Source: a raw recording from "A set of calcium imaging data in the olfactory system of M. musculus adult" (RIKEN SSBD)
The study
In vivo two-photon GCaMP imaging of sensory neurons, their axon terminals in olfactory bulb glomeruli, and mitral/tufted cells, collected to compare activity during nasal airflow (natural breathing, artificial sniffing or continuous flow) and during odors at several dilutions.

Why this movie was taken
It is one recording of many, the continuous-airflow condition at benzaldehyde 1:10000; a companion uses periodic artificial sniffs (one per 0.6 s). It films olfactory bulb mitral/tufted cells, inferred to be dendrites in glomeruli. GCaMP (variant not recorded) brightens when calcium rises. Both panels show the same 509 x 24 µm strip. Top, gray: fluorescence. Bottom: dF/F against the 41-46 s mean (black no change; red, yellow, white increasing; blue, cyan decreasing), 4 µm blur, detector offset not subtracted. The 188 frames, 0.106 s apart, are each the mean of 3 scans and cover 41.0-60.8 s of a 315 s recording. The first of six odor presentations is inferred, not recorded, to begin at about 48 s; its end is unknown, and the odor may be pulsed. No breathing trace; no motion or bleaching correction.

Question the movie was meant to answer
Does mitral/tufted calcium change around odor presentation under continuous airflow and, if so, where, when, in which direction and with what time course?

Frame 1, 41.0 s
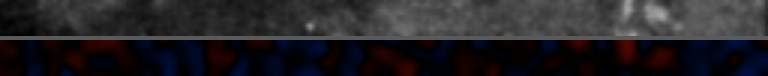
Mitral and tufted cells, the output neurons of the olfactory bulb, appear to be at a pre-odor baseline, with no coordinated calcium response along the strip. Small, weak dF/F patches of both signs are intermixed, as expected from detection noise plus perhaps some spontaneous activity; since this moment falls inside the reference window, values near zero are expected.

The filmed tissue is probably apical dendritic tufts in glomeruli. In mouse, each glomerulus gathers axons of sensory neurons expressing one receptor type, and their glutamate excites the tufts directly and through external tufted cells, while periglomerular and granule cells inhibit. GCaMP therefore reports calcium entering through voltage-gated channels and NMDA receptors, and a fall can mean suppression of ongoing firing.

Mouse glomeruli are typically 50-100 µm wide, so this 509 µm strip could cross several. Resting fluorescence is mostly diffuse, as in dense fine neuropil, with a few compact bright profiles that may be thicker dendrites or cell bodies; their brightness could reflect expression as much as calcium.

Continuous airflow should remove most of the sniff-locked drive from odor sampling and from airflow-sensitive sensory neurons. The test is whether benzaldehyde, expected near 48 s, excites or suppresses particular glomeruli, and whether that response lasts.

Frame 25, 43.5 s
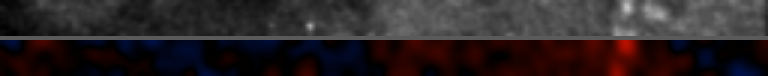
Before the odor is due, the mitral/tufted dendrites show what looks like spontaneous, locally shared calcium activity. Through 43.1 s, broad weak patches rise and fall without settling, and the neuropil around the compact bright profiles mostly sits slightly below its mean. By 43.5 s, dF/F is above baseline along roughly 200 µm of neuropil, strongest in the narrow elongated profile, while the left half stays mixed. The shift developed within about 0.4 s of near-baseline signal there.

A shared rise this broad is hard to explain by detection noise alone. One likely source is spontaneous bursting: in slices, external tufted cells burst intrinsically, and dendritic glutamate release plus gap junctions synchronize tufts within a glomerulus. The width could mean several glomeruli rose together. A small focus shift remains a real alternative, particularly for the sharp-edged profile, and persistence is unknown. Any odor response must therefore exceed or outlast this ongoing fluctuation.

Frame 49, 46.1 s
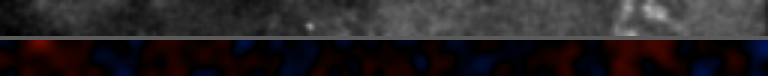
The mitral/tufted dendrites enter the last two seconds before the expected odor with no sustained calcium change. The shared rise in the neuropil and narrow profile was back near baseline by 44.0 s, dipped slightly below it at 44.4-44.8 s, then returned to weak, mixed signs. At 46.1 s dF/F is only faintly raised around the compact profiles.

So the 43.5 s event was a brief transient. Full recovery in about 0.4 s could fit a short burst only if the GCaMP variant is fast, since indicator decay often takes several hundred milliseconds or more. The narrow profile also dims and later sharpens, which makes tissue movement, perhaps from breathing or heartbeat, more likely than my earlier note allowed; spontaneous bursting remains possible. The dip need not mean inhibition, because the reference mean includes the rise.

These fluctuations set the pre-odor noise level: a convincing benzaldehyde response should be larger or last longer, and keep to particular glomeruli.

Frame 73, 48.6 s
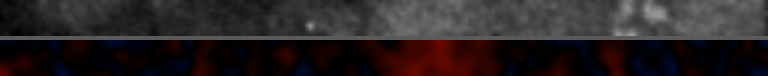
A glomerulus-sized patch of mitral/tufted neuropil is briefly active in the middle of the strip, about 0.6 s after the inferred odor onset, but it cannot be called an odor response. Its dF/F went from about 10% below baseline at 48.1 s to about 9% above it at 48.6 s, while the tissue on either side stayed mixed. The timing and confinement would suit benzaldehyde-driven sensory input to one glomerulus.

The same territory, however, made a rise of about 8% at 46.6-46.7 s, before the odor was due, and fell back by 47.0 s. The adjoining neuropil, toward the compact profiles, then rose by about 6% at 46.9 s and had mostly lost it by 47.4 s. Neighboring territories therefore fluctuate separately, each roughly as one unit, and the middle one fluctuates most. This favors spontaneous glomerular bursting more than my last note did, since a focus shift should disturb the sharp profiles most; it remains possible. The dip at 48.0-48.2 s is too short to indicate inhibition. Persistence or growth beyond these earlier swings would be the deciding evidence.

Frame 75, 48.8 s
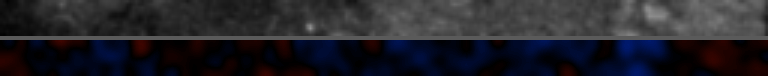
The mitral/tufted neuropil in the middle of the strip did not sustain its rise. Its dF/F fell from about 9% to 3% by 48.7 s and is slightly below baseline at 48.8 s, so this was not the start of a lasting benzaldehyde response.

The cause of so small a rise stays open. The fall is faster than calcium clearance would usually allow, since even fast GCaMP variants often take over 0.1 s to lose half their signal, but frame-to-frame noise of a few percent could make a real decay look that abrupt. The middle tuft's swings have followed those of the sharp profiles only loosely, so a focus shift does not explain them well, and spontaneous glomerular activity remains possible.

A weak dip now spans the central neuropil and is deepest at the narrow profile, which dims while its compact neighbor stays distinct. Early odor-evoked inhibition lowering tonic firing is possible, but so fast a drop centered on a sharp structure better suits a slight focus shift. Suppression would need to persist across the neuropil.

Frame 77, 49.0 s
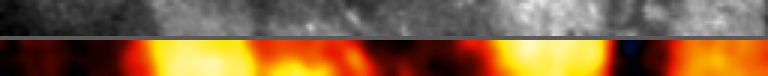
Several glomeruli have switched on together, and this is the first convincing candidate for a benzaldehyde response. Mitral/tufted calcium went from baseline at 48.8 s to strongly raised by 49.0 s in two sharply bounded territories about 70-75 µm wide. The left one led at 48.9 s, and the right one nearly caught up a frame later. A third, at the right edge, rose only by 49.0 s, and neuropil beside the left one is following more weakly, along with a thin oblique process, probably a dendrite.

Abrupt borders at glomerular width suggest receptor-specific sensory input, with glutamate depolarizing each shared tuft. Staggered onsets could reflect differences in receptor sensitivity or local inhibition. The delay of about 0.8 s from the inferred onset may include odor delivery.

Movement is a poor explanation, since the compact profiles between the two right-hand territories hold position without brightening. The middle of the strip stays weak, so its 48.6 s rise was probably no forerunner, and the 48.8 s dip did not become widespread suppression.

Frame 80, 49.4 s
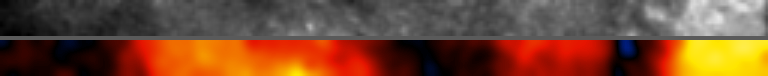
The responding glomeruli are now passing through brief calcium transients, each on its own schedule. The right-central mitral/tufted territory was already falling at 49.2 s and has lost about three quarters of its rise by 49.4 s. The left one, although first to rise, held until 49.2 s and then declined at a similar rate, so it differs in when excitation ended rather than in how fast calcium clears. The right-edge one kept climbing, peaked near 49.3 s and has lost about a third by 49.4 s. A shared brightness or focus change cannot make neighbors move in opposite directions, so the case for glomerular activity is stronger.

Because GCaMP lags calcium, excitation had probably dropped in the right-central tufts by about 49.1 s. Periglomerular feedback onto sensory terminals and tufts could curtail it, as could a brief odor pulse; the unequal durations may add receptor-specific input or adaptation.

This decay suggests a fairly fast indicator, so I was too quick to weigh the 43.5 s recovery against bursting. Neuropil between the left and right-central territories is back near baseline, without clear suppression.

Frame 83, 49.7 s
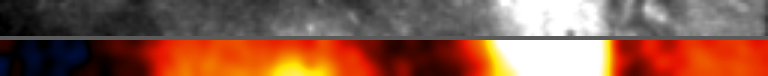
The right-central glomerulus has fired again, far more strongly than the first time. Its mitral/tufted tuft was down to about 14% at 49.5 s, then rose across its whole 70-80 µm width by 49.6 s and exceeded the display range by 49.7 s, so its peak cannot be read. A rise this abrupt suggests synchronous depolarization of the shared tuft by a volley of sensory glutamate, probably amplified by external tufted bursting.

The left tuft kept falling until 49.6 s and rises at 49.7 s. The neuropil beside it, which followed weakly before, had already stopped falling at 49.6 s and is now the brighter of the two, so it probably includes another glomerulus. The right-edge glomerulus, near its low at 49.6 s, begins to recover. The order has changed, with right-central now leading.

Adaptation, suggested at 49.4 s, cannot explain right-central's early decline, given this larger return. Its two onsets are about 0.64 s apart, matching the 0.6 s sniff cycle of the periodic-airflow companion, so pulsed odor or leftover cyclic airflow is a good candidate. Intrinsic bursting remains possible, and one interval cannot establish a rhythm.

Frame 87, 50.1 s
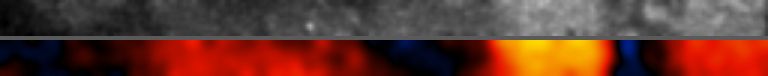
The responding glomeruli have completed a second, more synchronous burst and are now declining together. The left and right-edge mitral/tufted tufts joined right-central at 49.7-49.8 s, each brightening abruptly across its own territory. All three were clearly falling by 50.0 s, although right-central stays the most active at 50.1 s. In the first round, by contrast, neighbors moved in opposite directions.

Each glomerulus has now fired twice, with peaks roughly 0.6-0.75 s apart. That three glomeruli repeat at similar intervals favors a shared drive, such as pulsed odor, over independent bursting, though one repeat is still not a rhythm. Residual breathing is less likely, because the tufts showed little of the strong sniff-locked rhythm that periodic airflow imposes before odor in the companion recording. External tufted bursting may amplify each volley, and inhibitory feedback may help end it.

Neuropil between the left and right-central territories is close to baseline at 50.0-50.1 s, and the narrow profile right of right-central dims only as much as it has without odor activity. Neither gives evidence of lateral inhibition.

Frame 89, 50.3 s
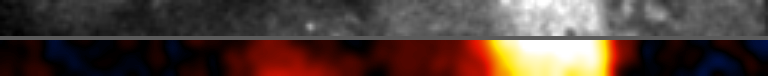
The right-central glomerulus has fired a third time, while the other main responders have stopped. Its mitral/tufted tuft jumped from partial decay at 50.1 s to near the top of the display range at 50.2 s and stays there, while the left and right-edge tufts fell close to baseline. The neuropil beside the left tuft did not follow them: its fall halts at about 13-16%, which suggests a weak third volley there too. The whole group was therefore not shutting down.

Right-central's onsets are now about 0.64 s apart twice, which strengthens the case for rhythmic drive, perhaps pulsed odor. The others followed its second onset by about 0.1-0.2 s, so they may still join; a lower receptor sensitivity could delay them.

The left and right-edge tufts fell along similar curves, each losing about half its excess in 0.13-0.15 s, so ordinary calcium clearance and indicator decay explain both without a focus shift. Middle neuropil rises by about 11% at 50.3 s, beside strongly active right-central, so lateral inhibition gains no support there.

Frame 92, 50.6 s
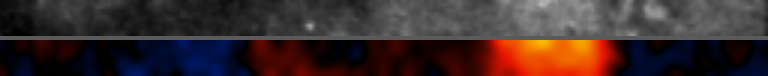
The right-central glomerulus is recovering from its third burst, while the left tuft has dropped below its pre-odor level. Right-central mitral/tufted calcium fell smoothly from near the top of the display range at 50.3 s to about 44% at 50.6 s, with no new step up. That decline suits calcium clearance and indicator decay after a brief volley, with excitation probably over by about 50.3 s.

The left and right-edge tufts did not follow within 0.2 s, as I had thought they might. The neuropil beside the left tuft keeps a fading rise of about 9%, so the third volley probably reached that territory weakly. A weaker volley might reach only the most sensitive glomeruli, but intrinsic bursting or local inhibition of the others is also possible.

The left tuft itself, which led the first burst, slides in three steps to about 8% below baseline, already deeper than any of its pre-odor fluctuations. Reduced tonic firing after its bursts is a good candidate, through local inhibition, after-hyperpolarization or reduced sensory release. The right-edge tuft is only weakly below baseline. If right-central follows its rhythm, it should fire again near 50.8 s.

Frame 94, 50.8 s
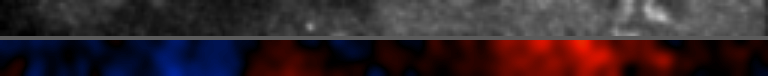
The right-central glomerulus is still recovering from its third burst and has not visibly started a fourth. Its mitral/tufted dF/F falls in both frames, from about 30% to 19%, and the residue is strongest on the side facing the compact profiles. Excitation therefore has probably stayed low since about 50.3 s. A 0.6 s rhythm put the next onset near now, so a delay beyond another frame or two, or a much smaller volley, would suggest that the drive is weakening or irregular.

The left tuft, first to respond at 48.9 s, stays about 10% below baseline across roughly 60 µm, with a fairly sharp border against the weakly raised neuropil beside it. The dip fills the territory that had burst, which a general brightness loss would not do. Its tonic firing has probably dropped, through periglomerular inhibition, after-hyperpolarization or reduced sensory release.

The right-edge tuft is back near baseline, so its own dip has not yet lasted. The compact profiles sharpen as they gain a weak rise, which better suits a slight focus shift than new firing.

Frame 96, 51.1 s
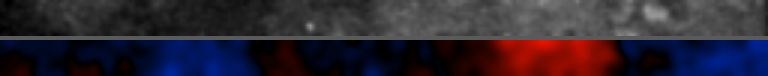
The right-central glomerulus has stopped recovering, probably because a much weaker fourth volley has reached it. Its mitral/tufted calcium holds at 18-19% from 50.8 to 51.1 s, whereas the decay of the third burst should have taken it to about 10%. The added excitation comes roughly 0.6-0.8 s after the third onset, so the rhythm may be continuing while the response to it fades, as adaptation or a shrinking odor pulse would produce. Sparse, unpatterned firing could also hold the signal up.

The right-edge tuft moves from weakly raised to about 14% below baseline across its width. The nearby compact and narrow profiles barely dim, so a focus shift explains this poorly; reduced tonic firing through lateral or periglomerular inhibition, or after its own bursts, is possible. The left tuft sinks further, to about 13% below baseline, with a stable border. Two of the three main responders are therefore below their pre-odor level while right-central stays active, although their firing was not measured.

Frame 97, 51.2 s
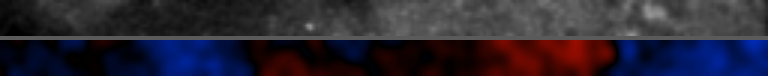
The right-central glomerulus is declining again after its plateau, so whatever weak excitation held its mitral/tufted calcium up from 50.8 to 51.1 s has probably lapsed. Its dF/F drops in one frame from about 19% to 12%, most on its left side, while the side facing the compact profiles keeps more. The plateau therefore looks like a small, brief volley rather than continuing input.

The left tuft reaches its lowest level, about 14% below baseline, after sinking steadily for some 0.8 s. That far exceeds its pre-odor fluctuations and keeps to the territory that burst, while weakly raised signal persists beside it, so lowered tonic firing is the best explanation. In other mouse recordings, suppressed mitral/tufted calcium nearly always came with reduced glutamate (PMC8059884), so weaker sensory release is as plausible as periglomerular inhibition or after-hyperpolarization.

The right-edge tuft stays about 16% below baseline. The dip now extends more weakly across the compact profiles to right-central's border; those hold their positions, but a small focus shift may add to it there.

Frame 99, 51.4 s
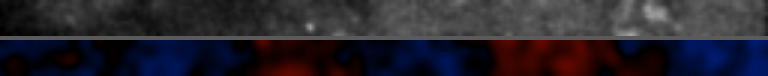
The glomeruli are quiet between bursts, and the right-central mitral/tufted tuft continues to lose calcium slowly. Its dF/F eases from about 12% at 51.2 s to 8% by 51.4 s, with no step up. About 1.2 s have now passed since its third onset without another full burst. The drive or the response to it has therefore weakened, through odor ending, receptor adaptation or feedback inhibition; the frames cannot separate these.

The left tuft is recovering, from about 14% to 7% below baseline, as if its tonic firing were returning. The right-edge dip also eases, to about 11% below, and withdraws from the compact profiles while the tuft itself stays low. Because the dip persists in the tuft after the profiles return to baseline, a focus shift is not enough to explain it. Lifting inhibition, fading after-hyperpolarization or returning sensory release could all produce this recovery. The neuropil left of right-central dips only at 51.4 s, within its usual fluctuation, while weakly raised signal persists in the territory beside the left tuft.

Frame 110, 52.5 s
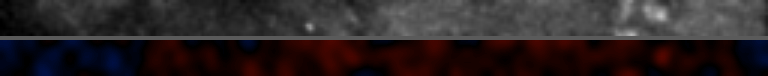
The glomeruli remain without a burst, while the two suppressed tufts recover at different times. The left mitral/tufted tuft climbed back to baseline by 51.7-52.0 s, ending a dip of about 1.3 s. The right-edge tuft stayed 5-13% below baseline through 52.4 s, well beyond its brief pre-odor dips, with a fairly stable border beside the compact profiles, which themselves stayed near baseline. Right-central kept a weak rise of about 6%. Reduced tonic firing at the right edge could follow periglomerular or granule-cell inhibition, hyperpolarization after its own bursts, or weaker sensory release; slow local focus drift is less likely but not excluded.

By 52.5 s most of that tuft is back near baseline. Because the left tuft recovered earlier, the two dips probably did not end through one common release. Neuropil between the left and right-central territories also reversed early, by 51.8 s.

Most of the strip is now weakly raised without glomerular borders, resembling the pre-odor rise at 43.5 s. Shared low-rate activity or a small focus shift fits better than a new odor volley.

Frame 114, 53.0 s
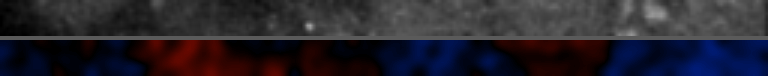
The left tuft has rebounded: its mitral/tufted calcium, below baseline until about 51.8 s, is now about 8% above it, more than in any pre-odor fluctuation. The rise keeps to the territory that burst and then dipped, so its tonic firing has probably overshot on recovery. Rebound from inhibition or hyperpolarization, or a return of sensory release, would suit this better than residual excitation from the bursts, which had ended before the dip.

Elsewhere the weak shared rise has broken up without a new burst. Right-central's residue fades to about 2%. The middle neuropil falls from 52.8 s to about 8% below baseline, no deeper than its earlier swings. The right-edge tuft drops again at 52.8 s and is about 12% below baseline by 53.0 s, so its recovery at 52.5 s was only an interruption. That repeat supports reduced tonic firing there, though it is less clear than the earlier dip.

The compact profiles flare and sharpen at 52.6 s, then fade below baseline by 53.0 s while holding position. A focus shift fits that better than firing, and may deepen the neighboring right-edge dip.

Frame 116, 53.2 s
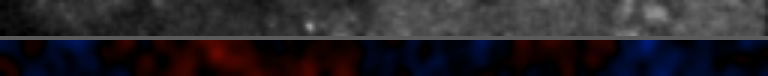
The left mitral/tufted tuft keeps its rebound while the weaker contrasts elsewhere fade. Its rise peaks at about 9% at 53.1 s and is patchier, near 5%, by 53.2 s, without the abrupt step of its earlier bursts. It occupies the territory that had been suppressed, so renewed low-rate firing suits it better than slow drift, which should not respect that border.

The right-edge tuft recovers in steps, shallower at 53.1 s and near baseline over its outer part by 53.2 s, while the dip remains around the compact profiles and the neuropil just beside them. A tuft inhibited as one unit should recover across its width, so the leftover dip around sharp structures better suits a small focus shift. This second right-edge dip is therefore weaker evidence for suppression than the one at 51.1-52.4 s, which persisted while the profiles stayed near baseline.

Right-central nearly loses its weak rise at 53.1 s and partly regains it, a change within ordinary fluctuation. The middle dip also becomes shallower, so lateral inhibition there gains no support.

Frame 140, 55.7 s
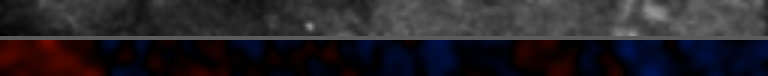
The responding glomeruli fire no burst, large or small, through 55.7 s, so any benzaldehyde drive still present is too weak or irregular to recruit whole tufts as it did at 49-50 s. The odor's end is unknown, so odor removal, adaptation and feedback inhibition remain inseparable.

The left mitral/tufted tuft keeps its rebound at about 5% until 54.1 s, then lets it fade to 2-3% by 55.3 s and near baseline by 55.7 s. That slow loss suits elevated low-rate firing settling back to its pre-odor level, though drift could contribute to the last part. Right-central's weak rise has lapsed by 54.7 s and stays within noise afterward.

The middle neuropil dips at 54.0 s, rises by about 12% at 54.3 s and dips again, swings as large as those before the odor, which argues against sustained lateral inhibition. The right-edge dip recurs but keeps lapsing, so later suppression there remains unproven. The compact profiles flare at 53.6 s and dim repeatedly afterward while largely holding position, as focus shifts would produce. The far-left rise at 55.7 s lies in very dim tissue and is weak.

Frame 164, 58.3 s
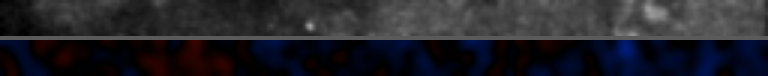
The glomeruli have settled into activity no stronger than the pre-odor fluctuation in most places, with no whole-tuft burst in any frame. The response supported so far is therefore a brief episode of repeated excitation near 49-50 s, followed in the left tuft by a dip below baseline and a weak rebound, rather than a sustained calcium plateau. Falling odor input, receptor adaptation and feedback inhibition would all leave mitral/tufted cells this quiet.

Right-central stays within noise of baseline, so its residual excitation has probably ended. The left tuft drops to baseline by 56.4 s and then regains a patchy rise of up to 5% from 57.0 s, which could be low-rate firing or drift. The far-left rise was gone by 56.2 s and briefly reversed, so it was not a new response.

The right-edge tuft stays mostly below baseline until 57.4 s, rises at 57.8 s and dips again. Weak, intermittent inhibition is possible, but the compact profiles also switch between brightening and dimming in place, so focus shifts may contribute.

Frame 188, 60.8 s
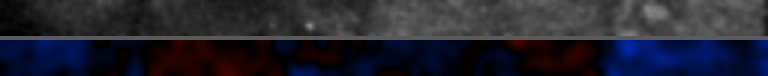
A single glomerulus in the middle of the strip becomes active late, while the benzaldehyde-responding tufts stay without a burst. Its mitral/tufted neuropil is at baseline at 59.4 s, rises about 10% by 59.5 s across roughly 70-80 µm, holds until 60.0 s and is back near baseline at 60.1 s. The rise is no taller than its largest pre-odor swing but lasts far longer. It stops sharply at right-central's border, and the narrow profile stays dim, so a focus shift explains it poorly. Spontaneous tuft bursting, perhaps led by external tufted cells, is likely; a response to odor removal is possible, since the odor's end is unknown. The same territory rose briefly at 48.6 s.

The left tuft keeps a patchy rise of 2-5% from 58.9 s, which could be low-rate firing or drift. The right-edge dip comes and goes, and the narrow profile flares at 60.4 s, so late suppression there remains unproven. The recording therefore supports brief, repeated excitation near 49-50 s, mainly in three glomeruli, followed by a clear drop below baseline in the left tuft and a less certain one at the right edge, with no sustained activation.

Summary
In the olfactory bulb, receptor-specific sensory axons excite mitral/tufted dendrites within glomeruli, while local interneurons inhibit the circuit. GCaMP here probably reports dendritic tuft calcium. From 41 to 48 s the tufts showed only weak, brief fluctuations, including a shared rise at 43.5 s. Between 48.8 and 49.0 s, left and right-central territories about 70 µm wide switched on abruptly, followed by a right-edge tuft and, more weakly, neuropil beside the left one. These tufts declined on separate schedules, then burst again at 49.6-49.8 s. Right-central fired a third time at 50.2 s, with at most a weak third volley beside the left tuft, and plateaued at 50.8-51.1 s as if a small fourth volley had arrived. Meanwhile the left tuft sank to about 14% below baseline by 51.2 s, recovered by 52.0 s and rebounded to about 9% above it at 53.1 s; the right edge was low at 51.1-52.4 s. No comparable burst followed, and a transient middle-strip rise came at 59.5-60.0 s. Shared sensory volleys, amplified by external tufted cells and curtailed by inhibition, would fit, but neither mechanism was measured.

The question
Partly. Mitral/tufted calcium clearly increased about 0.9-1 s after the inferred odor onset, mainly in three glomerulus-sized territories plus neuropil beside the left one. The response was repeated bursts over roughly 1.5 s, with right-central outlasting the others, rather than a sustained plateau. A decrease followed in the left tuft, far beyond its pre-odor fluctuation and confined to its own territory; the right-edge dip is less certain. The periodic-airflow companion, which appears to show the same strip, repeats the responding territories, right-central's prolonged bursting and the left tuft's dip, so these are unlikely to be chance. One presentation per recording with inferred timing and no blank control still cannot prove that benzaldehyde caused them. Clipped peaks, and an unsubtracted offset, prevent comparison of response sizes.

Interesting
1. Right-central's three onsets were about 0.64 s apart despite continuous airflow, close to the companion's 0.6 s sniff cycle. Before odor, the strong sniff-locked rhythm of the companion is nearly absent here, which favors pulsed odor over residual breathing or intrinsic bursting. I am confident of the repeats but not of their cause. Record respiration and odor concentration over many trials, then block glutamate receptors locally.

2. The left tuft led at 48.9 s, right-central led the second burst, and only right-central clearly fired a third. Receptor sensitivity, adaptation or inhibition could reorder them. The order is clear in this trial; its cause is a guess. Repeat several concentrations while imaging sensory terminals and tufts in two colors.

3. The left tuft went from burst to suppression to rebound while right-central was still active and the neuropil beside it was not suppressed. I am confident of the dip and fairly confident of the rebound. Lateral inhibition, after-burst hyperpolarization or reduced sensory release could cause them; in other mouse recordings, mitral/tufted suppression nearly always came with reduced glutamate (PMC8059884). Test with a glutamate sensor beside the calcium signal, voltage imaging and silencing of periglomerular cells.

